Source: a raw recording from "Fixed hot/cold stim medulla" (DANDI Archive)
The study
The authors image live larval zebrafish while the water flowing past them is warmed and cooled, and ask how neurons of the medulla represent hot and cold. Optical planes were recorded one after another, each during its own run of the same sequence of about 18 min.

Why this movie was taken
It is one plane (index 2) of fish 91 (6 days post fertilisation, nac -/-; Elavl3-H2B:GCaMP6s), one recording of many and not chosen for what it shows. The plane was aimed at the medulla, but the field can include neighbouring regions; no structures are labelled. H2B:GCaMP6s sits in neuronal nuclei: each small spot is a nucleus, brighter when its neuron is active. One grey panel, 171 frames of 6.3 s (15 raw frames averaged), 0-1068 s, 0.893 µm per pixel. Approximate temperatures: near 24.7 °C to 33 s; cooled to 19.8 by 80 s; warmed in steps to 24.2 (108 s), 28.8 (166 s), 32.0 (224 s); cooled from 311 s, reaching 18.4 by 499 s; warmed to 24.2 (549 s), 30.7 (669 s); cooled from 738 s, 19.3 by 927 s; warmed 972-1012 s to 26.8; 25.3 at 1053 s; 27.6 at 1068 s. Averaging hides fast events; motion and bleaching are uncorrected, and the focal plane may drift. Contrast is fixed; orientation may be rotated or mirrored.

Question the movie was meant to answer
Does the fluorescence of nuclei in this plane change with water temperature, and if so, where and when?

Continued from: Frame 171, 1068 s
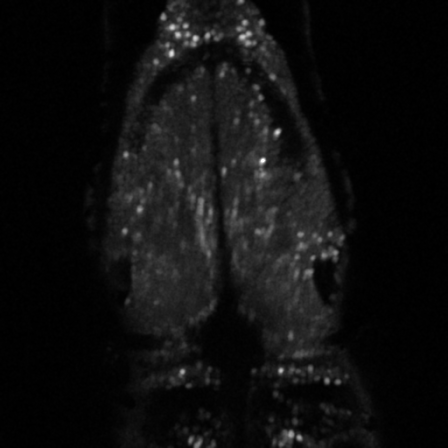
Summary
Hindbrain neurons carrying H2B:GCaMP6s responded most consistently to cooling. In larval zebrafish generally, trigeminal and other somatosensory neurons relay skin temperature to hindbrain circuits that help steer swimming; those inputs are not visible here. Two bilateral populations stood out. Clusters lateral to the probable fourth ventricle brightened during all three large coolings, starting by 346 s and 760-785 s in the second and third while the water was still near 28 °C. They peaked as fast cooling ended (421-427, 930 s) and then declined in steady cold. Paramedian neurons rose with the clusters in the first cooling (31-50 s), joined later in the others (396-415, 879-930 s, near or below 23 °C), and held steady through the cold. Both fell together on each rewarming (88-101, 509-528, 980-993 s). Warm phases lit other cells: lateral groups nearer the tapered end and deeper paramedian columns. Brief bilateral bursts at 572 and 635 s, and probably 113 s, look swim- or arousal-related. Jolts and slow drift repeatedly changed which neurons were sampled.

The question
Yes for two groups, with limits. Fluorescence rises with cooling in the clusters lateral to the ventricle and in paramedian neurons. Closely matched layers at 264 and 390 s differ mainly in cluster activity, and shut-off in place at 503-521 and 986-993 s supports cold tuning of paramedian cells. The clusters sag when cooling nearly stops (816-870 s), climb when it resumes, and decline in steady cold, so they probably follow falling temperature strongly, with some dependence on cold. A neighbouring plane of this fish, recorded in its own run, gave similar time courses for both. Warm responses, including lateral-edge cells early in rewarming, remain uncertain. Drift, slow nuclear calcium and one fish prevent assigning tuning to individual cells.

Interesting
1. The fish or mount jolts mainly in warm or warming water: after each rewarming from cold (113, 534, 999 s) but also near 151, 270, 653, 729 and 1068 s, and almost never during long coolings. The slow shifts in depth also follow the temperature programme and recur in a neighbouring plane, so thermal movement of the mount probably causes much of them; struggling may cause the jolts. Tail recording and a paralysed or fixed fish would separate the two.

2. Clusters adapt while paramedian neurons persist. In steady cold tracked cluster nuclei lost about a quarter or more of their brightness and paramedian nuclei a tenth or less, before both fell with rewarming. The clusters may report cooling and the paramedian cells hold cold information. I am moderately confident, since drift contributes. Long cold holds and varied cooling rates with motion-corrected volumetric imaging would test it.

3. Warm- and cold-phase activity may occupy neighbouring but separate cells. In similar layers, lateral groups bright at 163, 283 and 647 s lie about 25 µm nearer the tapered end than the cold clusters. Confidence is moderate for the separation and low for warm tuning, since movement could also drive these cells; tracking single nuclei through warm and cold steps while recording the tail would decide.

